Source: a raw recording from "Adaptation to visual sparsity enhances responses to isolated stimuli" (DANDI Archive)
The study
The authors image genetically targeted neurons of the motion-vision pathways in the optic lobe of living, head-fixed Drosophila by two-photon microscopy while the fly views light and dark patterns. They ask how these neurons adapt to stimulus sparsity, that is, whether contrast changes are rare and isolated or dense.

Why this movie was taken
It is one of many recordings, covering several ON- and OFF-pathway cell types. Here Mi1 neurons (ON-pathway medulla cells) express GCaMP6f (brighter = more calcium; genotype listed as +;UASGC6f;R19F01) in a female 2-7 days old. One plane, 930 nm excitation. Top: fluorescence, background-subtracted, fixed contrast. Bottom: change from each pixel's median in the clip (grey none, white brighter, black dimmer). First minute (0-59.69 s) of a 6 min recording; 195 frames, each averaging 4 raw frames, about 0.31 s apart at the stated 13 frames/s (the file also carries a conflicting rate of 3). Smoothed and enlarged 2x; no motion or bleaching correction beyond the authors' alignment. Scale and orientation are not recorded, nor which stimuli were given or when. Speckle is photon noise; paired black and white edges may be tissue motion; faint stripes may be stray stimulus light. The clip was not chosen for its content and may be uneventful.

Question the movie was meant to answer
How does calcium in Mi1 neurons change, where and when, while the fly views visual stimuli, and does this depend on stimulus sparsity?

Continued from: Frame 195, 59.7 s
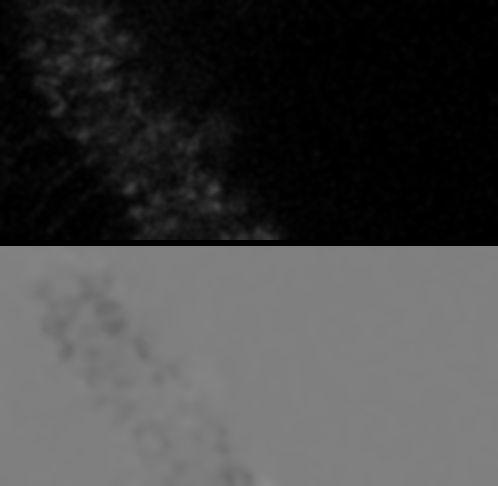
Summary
Mi1 neurons relay brightness increases, about one per retinotopic column, to the T4 motion detectors. From other work, light hyperpolarizes L1, which releases Mi1 from glutamatergic inhibition, with GABA pathways also contributing [PMC6845231], so Mi1 depolarizes and admits calcium. Here that calcium rose repeatedly across a slice of medulla, in arbors on both margins of the band and in fibres outside it. Seven shared rises, at about 4.6, 6.5, 8.6, 10.5, 12.9, 14.8 and 16.6 s, each followed by less than 0.3 s the onset of faint, square pulses of light outside the tissue, about 1 s on and 1 s off. These are probably full-field flashes leaking into the detector. After a quiet period (about 17.8-22.5 s), larger and longer responses appeared: one with a plateau of nearly 3 s (24.9-27.7 s), a patchy one that became broad (32.0-39.7 s), one nearly filling the band (45.5-46.5 s), and an upper-led one followed by a second rise (51.4-57 s). Several ended in a steady sweep along the band. Between them calcium fell below its clip median, probably as L1 inhibition returned. At 59.7 s the arbors were dim, and tissue or focus movement explains at least part of the final change.

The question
The movie answers this partly. During the flashes Mi1 calcium rises with light in nearly all columns, most toward the lower end, and falls when the light goes off. The seven band-wide peaks (roughly 100 to 145% above median) do not decline, so dense flashes cause no obvious fatigue within 13 s. Later the activity becomes local: upper columns alone (51.7 s), or upper columns and lowest tip with little between (32.6 s). Shutdown travels along the band in about 0.7 to 0.8 s, downward near 28 and 57 s and upward near 39 and 46 s. Opposite changes at 39.1 and 46.2 s rule out focus as the main cause. Another fly's recording of Tm1, an OFF cell, shows the same seven light periods. Its calcium also sweeps along its band near 27, 39, 46 and 56 s, in the same directions and at similar speed, at or slightly before the Mi1 shutdown. Shared timing in two flies makes a visual origin very likely, with dark edges moving over the columns. Dependence on sparsity is not answered: contrast, pattern and density are unknown, and the isolated later responses differ from the flashes in more than density.

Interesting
Column order changes between responses, and the sweeps run both ways. Edges moving in opposite directions across the retinotopic map would do this. Confidence is high in the order and moderate to high in the cause; mapping receptive fields and aligning the stimulus record would test it.

The fibres outside the band brighten with nearby columns (45.8, 54.2 s), and during the flashes they tend to peak first and fade while the arbors stay high. They may be Mi1 cell-body fibres, with a briefer calcium signal than the arbors. Confidence is moderate because focus also varies. Single-cell labelling with a calcium-insensitive second marker would test it.

Later responses reach two to three times the flash responses. The moving pattern may drive Mi1 better than uniform light, sparser input may have raised its gain, or the fly's state may have changed. Confidence is high in the size and low in the cause. Presenting the same contrast step densely and in isolation would separate these.

